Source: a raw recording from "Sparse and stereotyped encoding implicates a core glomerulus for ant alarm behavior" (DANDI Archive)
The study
The authors use two-photon calcium imaging of the antennal lobe, the brain's first smell centre, in living clonal raider ants (Ooceraea biroi). They ask how alarm pheromones are represented across its glomeruli and how alike this is between individuals. Ants were given alarm pheromones, general odorants or paraffin oil (negative control).

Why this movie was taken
It is one of many recordings, from the general odorant set. A 60-day-old transgenic worker expresses GCaMP6s in olfactory sensory neurons, whose axons end in the glomeruli; brightness rises with calcium. 48% ethylpyrazine is given from 2.3 to 7.3 s. Right antennal lobe; up is lateral, right is anterior (the picture may be rotated or mirrored). Left panel: fluorescence, dim planes brightened. Right panel: largest rise (dF/F) among the planes over the first two volumes; black is no rise or a fall, so falls are not shown. Forty volumes, about 1.2 s apart, 0 to 47.18 s; 0.385 µm per pixel. Each frame is a maximum projection of 8 of 33 planes (35-140 µm deep, 15 µm apart), so depth is lost and structures between planes may be missed. Sideways shifts were cancelled; remaining movement or depth drift can cause speckle, patches or bright edges at right. Contrast is specific to this movie.

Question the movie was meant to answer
Does calcium in the sensory axons change around the ethylpyrazine stimulus, and if so where, when and for how long?

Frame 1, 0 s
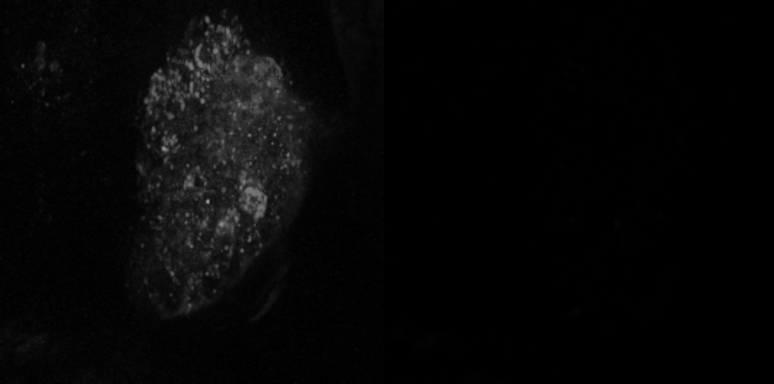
The right antennal lobe is at rest, before odour. Olfactory sensory neurons in the antenna send their axons here and sort them into glomeruli, the neuropil knots where they contact projection neurons and local interneurons. In insects, axons sharing a receptor type generally converge on the same glomerulus, so an odour's identity becomes a pattern of active glomeruli; clonal raider ants have about 500. When an odorant opens receptor channels in the antenna, spikes travel to the axon terminals and calcium enters through voltage-gated channels, driving transmitter release. Because GCaMP6s sits in the sensory neurons, it reports this input to the lobe, not the output of projection neurons.

The experiment asks which glomeruli ethylpyrazine recruits from 2.3 s, and for how long.

For now, the axons' resting GCaMP6s outlines the lobe as a grainy neuropil, with a brighter rounded, glomerulus-sized patch toward its anterior-medial side and dense puncta at its lateral end. The puncta may be axonal swellings, accumulated indicator or autofluorescent granules; resting brightness also depends on expression, so it does not identify active glomeruli. The dF/F map is almost empty, as expected because this volume helps define the baseline; it cannot exclude steady spontaneous firing.

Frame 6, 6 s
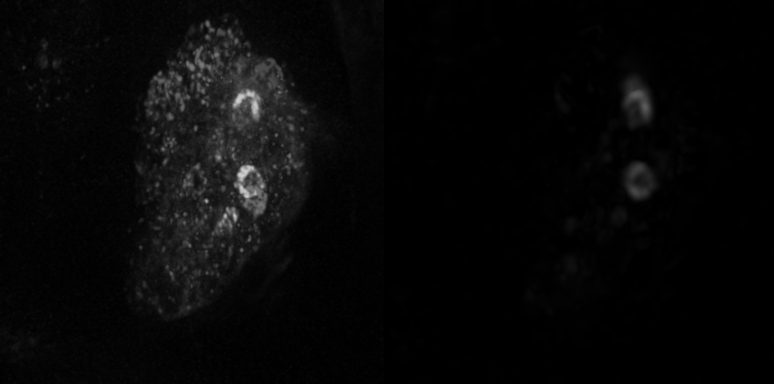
Ethylpyrazine is now driving a sparse input to the lobe: sensory axons of two glomeruli load with calcium while most of the neuropil stays near baseline. Just lateral to the glomerulus that was bright at rest, a neighbour's rim is faintly visible by about 4 s and strong by 5 s. A second, more lateral glomerulus appears clearly at 5 s and brightens sharply by 6 s, forming an arc. Its later rise could reflect weaker receptor affinity or slower spike recruitment, but the 1.2 s sampling and slow GCaMP6s blur such differences.

The hollow shapes fit axons ending in a glomerulus's outer shell, as in other Hymenoptera; the arc may be a shell cut obliquely. Nearby puncta hold position, so movement is an unlikely cause. The bright resting glomerulus shows little rise, confirming that baseline brightness does not predict response. A small medial cluster brightens weakly at 6 s, so its recruitment remains tentative.

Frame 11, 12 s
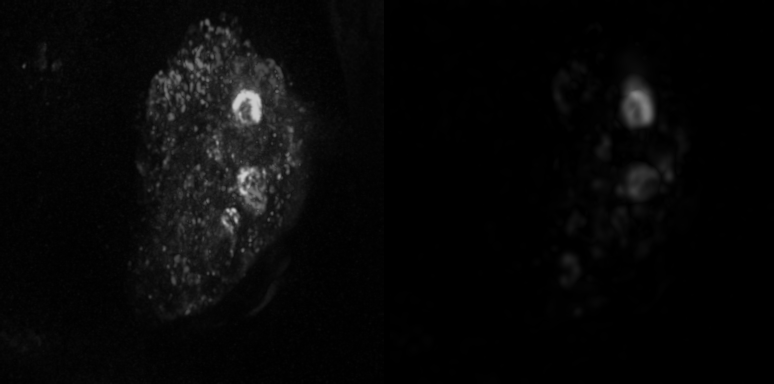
Ethylpyrazine delivery stops at 7.3 s, yet both responding glomeruli still hold raised calcium several seconds later, and the more lateral one keeps loading. Its arc thickens and brightens steeply until about 8 s, then more slowly to 11-12 s. Slow GCaMP6s decay could prolong a signal but not readily explain a further rise, so its sensory axons are probably still firing, perhaps because odour lingers in the airstream or antennal sensilla, or the receptor neurons fire on after odour ends.

The neighbour is near its plateau by about 7 s, and its rim is still strong at 11 s. Its dimmer, patchier look at 12 s resembles 8 s and coincides with the medial cluster sharpening, suggesting a depth shift rather than calcium clearance. That cluster is strongest at 8 s, appears again at 10 and 12 s but fades at 11 s, so I would now attribute its earlier tentative brightening to movement.

Not all the weak patches follow this alternation. A faint rise just anterior and lateral to the neighbour grows from about 6 s to roughly 85% above baseline by 10-11 s, and a fainter one near the posterior-lateral edge climbs steadily too. These may be other glomeruli receiving weak input, although slow drift could also produce them. Strong input still looks sparse.

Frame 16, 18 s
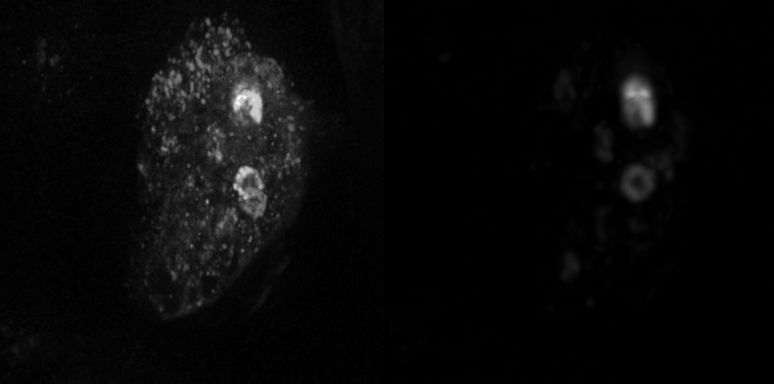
Ten seconds after ethylpyrazine delivery ended, the sensory axons of both recruited glomeruli still hold high calcium; the neighbour is at most slightly below its level at 14-16 s. GCaMP6s usually decays within a few seconds, so continued firing is likely, whether from lingering odour or receptor neurons slow to switch off; slow calcium clearance from the terminals could contribute.

The neighbour's rim regains a sharp ring around a dim core by 15 s and keeps it, supporting a depth shift rather than clearance at 12 s. The adjoining glomerulus that was bright at rest still shows little rise, so activity respects the boundary between them.

In the more lateral glomerulus, the lateral cap is clear again at 13 s. It was already present at 7 and 10-11 s and shrank at 8 and 12 s along with the depth shifts, so its return is not a late spread of activity. It then brightens by almost half between 17 and 18 s while the arc medial to it stays level. This may be more of its axon shell loading, or a slow depth drift bringing more of the cap into a sampled plane.

The medial cluster fades while a faint cluster posterior to the two glomeruli emerges, with a weak rise of about 70% that may be weak recruitment or drift. Strong input remains sparse.

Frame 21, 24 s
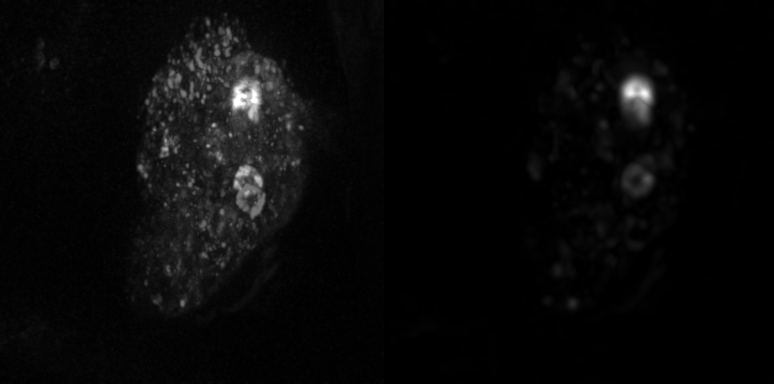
The sensory axons of both recruited glomeruli keep their calcium high to about 17 s after ethylpyrazine delivery ended, and from 18 to 23 s the response is essentially a plateau. GCaMP6s unbinding alone should have cleared much of the signal by now, so the receptor neurons are probably still firing. There is precedent: in flies, certain odorants drive a receptor neuron to fire for minutes after a half-second pulse, and some pyrazines are reported to act in a similar way [PMC4735300]. This movie cannot separate lingering odour from activity that outlasts it.

At 24 s, the more lateral glomerulus brightens in its lateral half while the neighbour's rim dims and becomes uneven. I would not read this as fresh input to one and clearance from the other: puncta sharpen at the lobe's medial pole, a patch appears at its posterior edge and weak dF/F speckle spreads at 23-24 s, so the tissue has probably shifted in depth. The arc also breaks into patches, as expected if a different level of its axon shell is now sampled. This makes drift a stronger explanation for the earlier lateral brightening too. No additional glomerulus is convincingly recruited.

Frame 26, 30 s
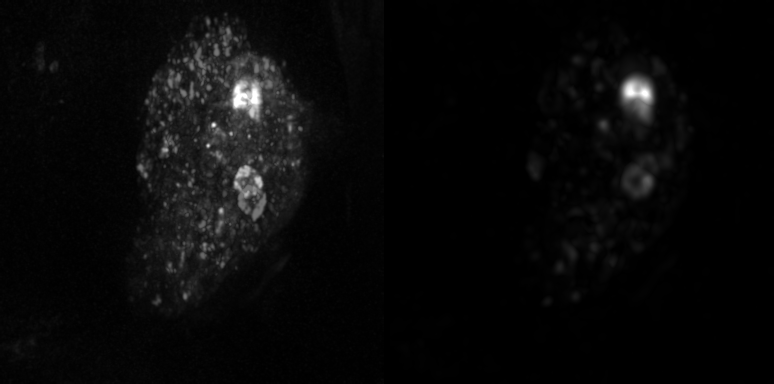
The sensory axons of both recruited glomeruli keep their calcium raised to about 22 s after ethylpyrazine ended, so their input has probably not switched off. The more lateral glomerulus dips at 28 s but is bright again by 29-30 s, and the neighbour's rim is clearer at 27 and 29 s than at 28 and 30 s; swings this brief are more likely movement than bursts of receptor firing. A patch at the lobe's posterior edge and puncta at its medial pole support this, because both fade at 27 and 29 s and return at 28 s and, more weakly for the puncta, at 30 s.

The lateral brightening does not track those patches, however: it weakens when they return at 28 s and is strong without them at 29 s. One depth shift is therefore too simple, and my 24 s reading was too confident.

The faint rise just anterior and lateral to the neighbour, present since about 10 s, stays at roughly 70-90% above baseline through these swings. Its steadiness favours weak recruitment of a third glomerulus, but a slow baseline change could also explain it.

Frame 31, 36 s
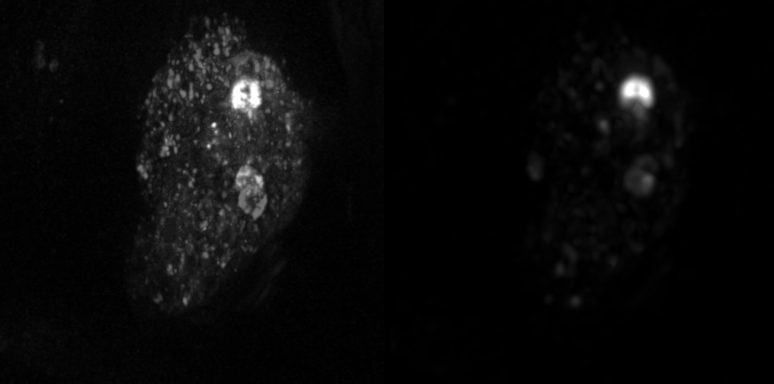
The sensory axons of the more lateral glomerulus still hold strong calcium about 29 s after ethylpyrazine ended, so these receptor neurons are probably still active. The signal in the lateral part of its shell is as strong as before, or stronger, but its medial extension fades from 33 s and stays weak. In resting fluorescence plus signal, the shell now looks like a compact ring around a dim core.

The neighbour's calcium remains above baseline, but its rim softens after 31 s, and by 34-36 s its dark core has largely filled in. Falling axonal calcium would dim the rim without filling the core, so the imaging planes have probably moved towards a cap of the shell. Some real decline may be hidden beneath that. The puncta at the medial pole return only at 35-36 s, after these changes began, so they are not a reliable gauge of the shift. The faint possible third glomerulus persists, and no new one is clearly recruited.

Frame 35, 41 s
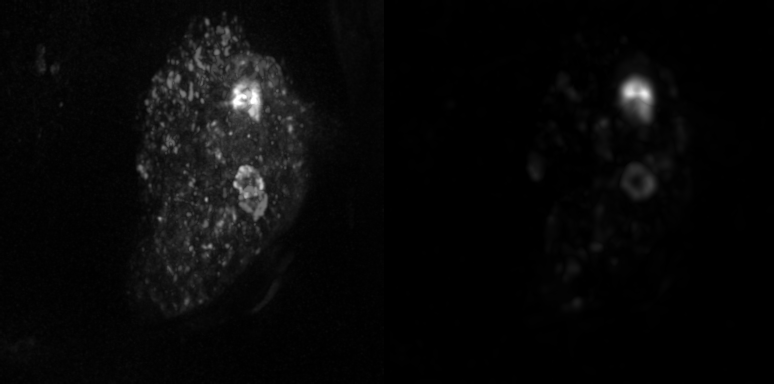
The sensory axons of both recruited glomeruli still hold raised calcium about 34 s after ethylpyrazine ended, so the response outlasts the stimulus many times over. Up to 40 s little changes: the more lateral glomerulus stays strong and the neighbour looks filled, with a faint arc just lateral to it.

Then, within one volume at 41 s, the neighbour regains a clean ring around a dim core, supporting a depth shift rather than calcium clearance as the cause of its earlier filling. In the same volume the lateral glomerulus dims laterally and regains its medial extension, while puncta change across the lobe and dF/F speckle drops. The tissue has probably moved back towards its baseline depth, making this a fairer comparison with rest.

The stronger lateral signal I noted at 36 s was therefore probably inflated by position, although some real decline now cannot be excluded. The faint arc nearly vanishes with the shift, so it depends on depth: it could be a third glomerulus caught only at that level or a baseline mismatch. The diffuse rise anterior and lateral to the neighbour persists through the jump, at about 60-70%.

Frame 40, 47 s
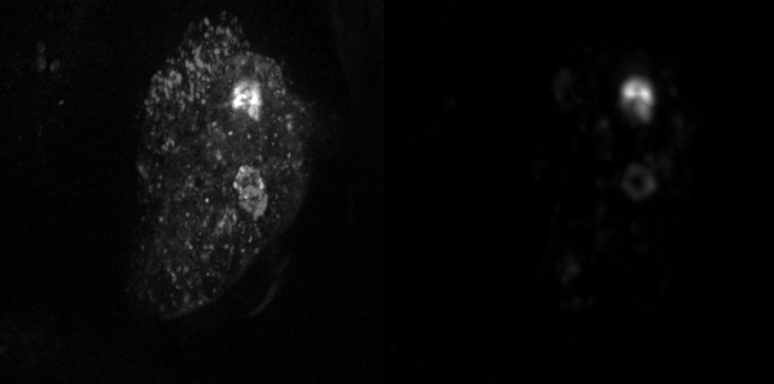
The recording ends with the sensory axons of both recruited glomeruli still loaded with calcium, about 40 s after ethylpyrazine ended, but the two have begun to part. The more lateral glomerulus remains strong. The neighbour's core fills and its anterior rim brightens at 44-46 s, but its clean ring returns at 47 s as the posterior-edge patch disappears, so this excursion looks like movement.

The fairest comparisons are between volumes with similar lobe texture: 42 and 47 s, and less closely 17-18 s. Between 42 and 47 s the neighbour loses about 15%, and across both late volumes it averages about a third less than at 17-18 s. The ring dims almost evenly and keeps its shape, while the adjoining bright glomerulus hardly changes, so bleaching is unlikely and the neighbour's input is probably declining slowly, though residual depth drift cannot be ruled out. The lateral glomerulus shows no comparable overall fall, though drift makes its trend hard to read.

A faint loop just anterior and lateral to the neighbour strengthens again at 44-46 s. It may be a weakly recruited third glomerulus sampled best at that depth, or a baseline mismatch.

Ethylpyrazine thus evokes sparse, spatially stable strong input that outlasts delivery. Whether lingering odour, persistent firing or slow calcium clearance sustains it remains unresolved.

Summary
In the clonal raider ant, olfactory sensory neurons carry odour information from the antenna to glomeruli in the antennal lobe. In insects, axons sharing a receptor generally converge on one glomerulus, so an odour becomes a pattern of active glomeruli. Spikes admit calcium into the axon terminals, where GCaMP6s reports this input.

At rest (0 s), baseline indicator outlines the lobe. During ethylpyrazine (2.3-7.3 s), calcium rises strongly in two glomeruli. The more medial one, beside a glomerulus already bright at rest, shows a faint rim by 4 s and nears its plateau by about 7 s. The more lateral one appears clearly at 5 s and rises steeply to about 8 s and more slowly to 11-12 s, after delivery ended. Both hold raised calcium to the end at 47 s, but the medial one slowly declines: at similar tissue positions it is about a third lower at 42-47 s than at 17-18 s. A few other places show weak rises (roughly 40-100%), and most other neuropil little. Later changes between ring, filled and patchy shapes, and the later brightening of the lateral glomerulus, probably come largely from depth movement.

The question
Partly answered. Calcium clearly rises in sensory axons of two glomeruli within a few seconds of ethylpyrazine onset (4-6 s), and is still raised about 40 s after delivery ended (12, 24, 36 and 47 s). Location and approximate onset are therefore clear. Total duration is not, because neither signal returns to baseline; 40 s is only a minimum. Weak rises, best seen anterior and lateral to the medial glomerulus from about 6 s, may be further recruited glomeruli, but drift leaves them uncertain. Sampled planes may miss others, and calcium falls are not shown. A second ethylpyrazine recording from this ant shows the same two strong glomeruli, and a 3-hexanone recording shows a much broader pattern, so airflow or solvent alone is an unlikely cause; a paraffin oil trial would be needed to exclude it.

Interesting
1. The two glomeruli differ in time course: the medial one plateaus by about 7 s and later declines slowly, while the lateral one rises to 11-12 s and shows no clear fall. The second trial looks similar. Their receptors may differ in affinity or deactivation. I am fairly sure of the difference, less of its cause, because depth drift and a possible signal ceiling distort the lateral one. Repeated trials at several concentrations, with faster imaging and a motion reference, would test it.

2. Calcium outlasts delivery by about 40 s. It is also sustained in ethylpyrazine recordings from two other ants, whereas most of this ant's broad response to 3-hexanone fades within about 20 s. So the indicator is not too slow in general, and prolonged receptor firing or lingering ethylpyrazine is more likely. In flies, certain odorants keep a receptor neuron firing for minutes after a brief pulse, and some pyrazines are reported to act similarly [PMC4735300]. I am confident calcium persists, but not why. Measuring odour at the antenna with a photoionisation detector while recording sensilla would separate the two; brief antennal nerve stimulation would measure calcium clearance in these terminals.

3. Calcium forms rings around dim cores (clear at 24 and 47 s in the medial glomerulus), suggesting that sensory axons end mainly in an outer shell, as labelled axons do in honeybee glomeruli [PMC4148592], perhaps leaving the core to other neurites. I am fairly sure of the ring but unsure of the wiring, because depth changes its shape. Finely spaced imaging of fixed lobes, with sensory axons, projection neurons and synapses labelled, would test this.

